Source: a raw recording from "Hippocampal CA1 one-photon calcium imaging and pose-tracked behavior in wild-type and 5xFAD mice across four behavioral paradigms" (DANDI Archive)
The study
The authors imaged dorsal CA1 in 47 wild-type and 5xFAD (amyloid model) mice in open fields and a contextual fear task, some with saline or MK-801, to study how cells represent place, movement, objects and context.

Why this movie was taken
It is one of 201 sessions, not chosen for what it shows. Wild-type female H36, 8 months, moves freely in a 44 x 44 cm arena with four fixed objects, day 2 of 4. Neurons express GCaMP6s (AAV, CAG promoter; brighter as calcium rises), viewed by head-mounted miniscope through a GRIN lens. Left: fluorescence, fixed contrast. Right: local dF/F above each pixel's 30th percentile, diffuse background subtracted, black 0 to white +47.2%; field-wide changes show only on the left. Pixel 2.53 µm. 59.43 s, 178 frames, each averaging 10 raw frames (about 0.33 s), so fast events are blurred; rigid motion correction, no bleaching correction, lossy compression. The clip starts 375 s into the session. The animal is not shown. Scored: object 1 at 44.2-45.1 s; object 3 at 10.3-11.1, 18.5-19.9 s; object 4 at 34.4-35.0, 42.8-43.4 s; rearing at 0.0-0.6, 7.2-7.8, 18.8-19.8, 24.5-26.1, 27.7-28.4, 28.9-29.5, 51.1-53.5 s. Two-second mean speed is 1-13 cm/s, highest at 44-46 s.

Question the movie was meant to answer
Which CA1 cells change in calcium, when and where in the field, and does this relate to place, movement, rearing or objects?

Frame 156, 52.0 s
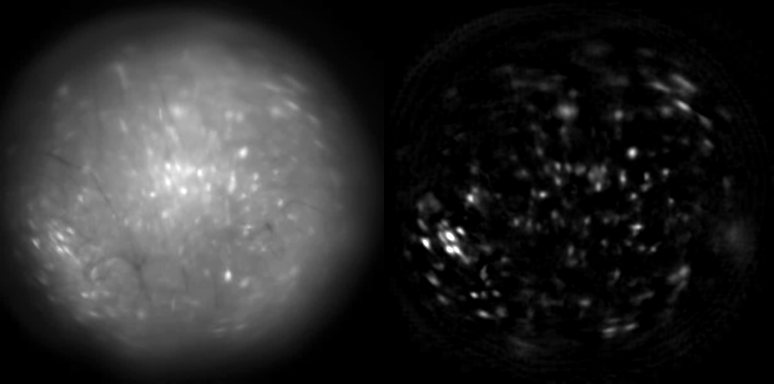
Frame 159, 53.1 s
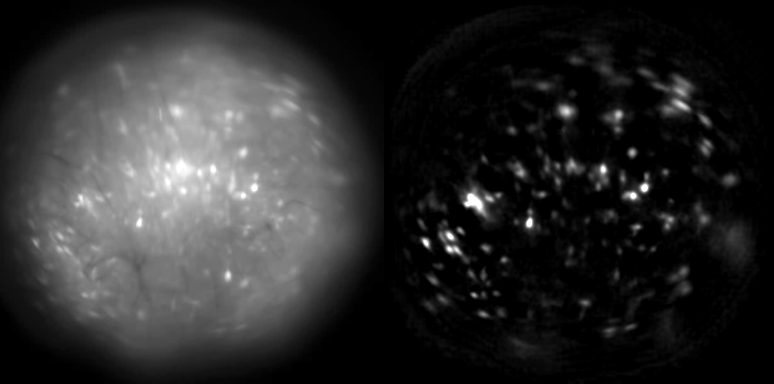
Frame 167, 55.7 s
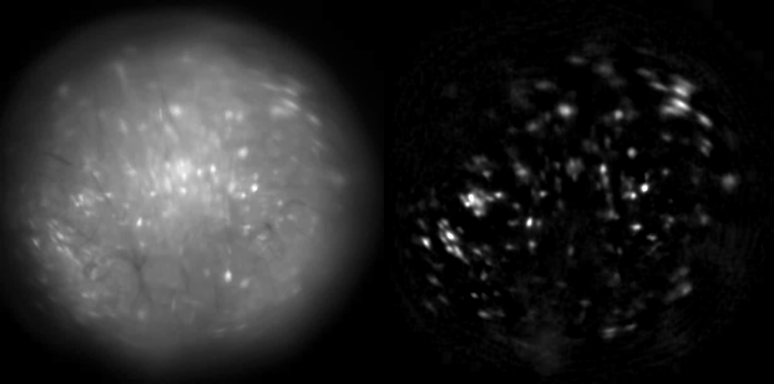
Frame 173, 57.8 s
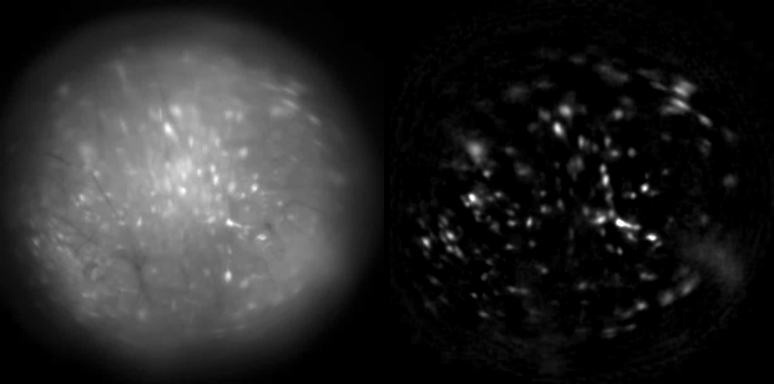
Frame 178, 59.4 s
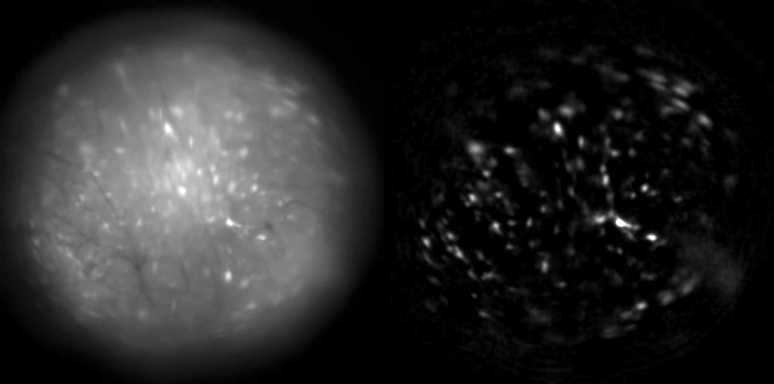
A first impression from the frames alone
A branched, dendrite-like calcium signal lights part by part and persists for at least 3 s. Seen: a bead on a thin stem brightens from about 55.7 s. Both branches then start within one frame at about 56.4 s and stay bright to the end, while the stem joining them to the bead brightens little. Known: somata usually dominate one-photon CA1 signals, and a single back-propagating spike would not last this long. Inference: this could be compartmentalised or repeated dendritic activity, a dendrite of an interneuron lying in the image plane (CAG is not cell-type specific), or glial calcium. Overlapping processes of several cells are the plain alternative. No rear or object visit is scored.

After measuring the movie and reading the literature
Apparent branched dendrite is probably several overlapping cells
A branching shape that seems to light up part by part in a mouse's hippocampus is probably several neighbouring or overlapping cells active at nearly the same time, because some of its parts light up without the others and its brightest arm lit up once, without the rest of the shape, the day before.

The question is whether a branched shape in the last seconds of this CA1 movie is one cell's dendrite lighting part by part. The shape is there: two beads, a faint stem, a left arm and a brighter right arm. The main spots rise in the raw fluorescence and are not made by tissue shift. The arms begin together at 56.1-56.4 s, as the first reader said.

Two tests that would settle it could not be run: demixing at the raw frame rate over the session, and a cell-type or depth marker. One result also limits the answer. The left arm never had a clear event of its own in two movies, so its separation from the right arm depends on one event the day before.

The other parts are easier to separate. Seven of 12 measured positions had a clear, centred event earlier in the minute. The stem spot lit at 22-26 s as a round, soma-like blob, and none of six clear stem-spot or bead events was accompanied by the right body. At 4-6 s a different elongated source crosses the right arm's origin, showing overlap. Against this, the upper bead and the junction rose together once in the rear, along with an unrelated cell, and the right body, arm and tip positions rose together once at 44 s.

On the previous day in the same mouse, the right body with its tapering process lit up in the same place and form. The match is 0.89-0.90; none of 1,475 random positions reaches 0.89. The lower bead, lower stem, junction and left arm stayed silent. Signal near the upper bead and stem spot was up at that time, but mostly from neighbouring positions. So the right arm can be active alone, shown for one event.

Persistence needs no repeated dendritic spikes: 48% of 304 transients here stay above half-height for 2.7 s or more, and the bright body is partly saturated.

The recording itself could create the impression. One-photon light collapses cells at several depths into one plane, averaging ten frames hides any order within 0.33 s, background removal sharpens a lower stem that rises only 4 raw units, and the clip ends before the event does.

The record mentions nothing similar in the text seen and no source paper was found. Source overlap and stray dendrite segments are standard knowledge, nearest in PMC5871355; traced interneuron dendrites are known from two-photon work, PMC6428725. The observation is confirmed. A composite is the best explanation, inferred rather than proven; cell identity and the left arm's owner stay open, in this one location in one mouse.

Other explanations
1. One cell with branch-specific calcium, at least left and right arms together (about 10%). For: shared onset once, chain-like form, left arm never clearly active alone. Against: right unit fired without the left arm in its 1 matched event on day 1; the stem spot and beads fire without the right body (0 of 6 co-rises), so the full tree as one cell is less likely than the arms alone.
2. Glial calcium in one or more parts (about 3%). For: CAG is not cell-type specific; the day-1 rise took 2.0 s. Against: transients decay like others in the field (half-decay 5.4 s on day 1) and no spreading front was seen. Not excluded without a marker.
3. Motion, focus or display artefact for the main spots (about 2%). Against: shift simulation and raw-panel rise. For the faint lower stem only (+4 raw units), out-of-focus light sharpened by background removal remains possible.
Chance: some 30 local clusters (>= 4 neighbouring onsets within 65 µm and one frame) occur in the minute, so co-onset is not exceptional. Going against pure chance, events with >= 5 neighbours exceed a time shuffle (32 vs 16 +/- 6), although one cell split into several blobs inflates that.

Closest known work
Nearest, PMC5871355 (CNMF-E; opened at passages): same - strong overlap of sources in one-photon microendoscopy, and segments of axons or dendrites crossing the focal plane; differs - a method, not this recording. Nothing is left as new beyond one more example.
PMC11992088 (CaliAli; opened at passages): same - overlap of neighbouring neurons and dendritic residuals mistaken for neurons; differs - multi-session method.
PMC6428725 (CA1 interneuron dendrites; opened at passages): same - in-plane interneuron dendrites with local signals in immobility and soma-dendrite spread in locomotion; differs - two-photon, head-fixed, GCaMP6f, dendrites traced to somata.
PMC9640570 (branch-specific dendritic spikes in PV interneurons; abstract only): analogue if the single-cell reading were right.

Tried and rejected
Displacement: simulated shifts do not reproduce the pattern. Duplicate frames: none. Unusual persistence: rejected against 304 transients. Whole-shape recurrence: stem and left-arm templates never exceed r 0.63 in day 1 or 0.62 in day 2 frames 1-165, while the same measure finds the right unit on day 1. Its right-arm template also finds nothing in day 2 frames 1-165 (maximum 0.47). Claim that every part fires independently: rejected on counting, only 7 of 12 positions had a clear centred event. Late-window correlations and the shuffle test were not used as proof, as they rest on one shared rise and on possibly split cells.

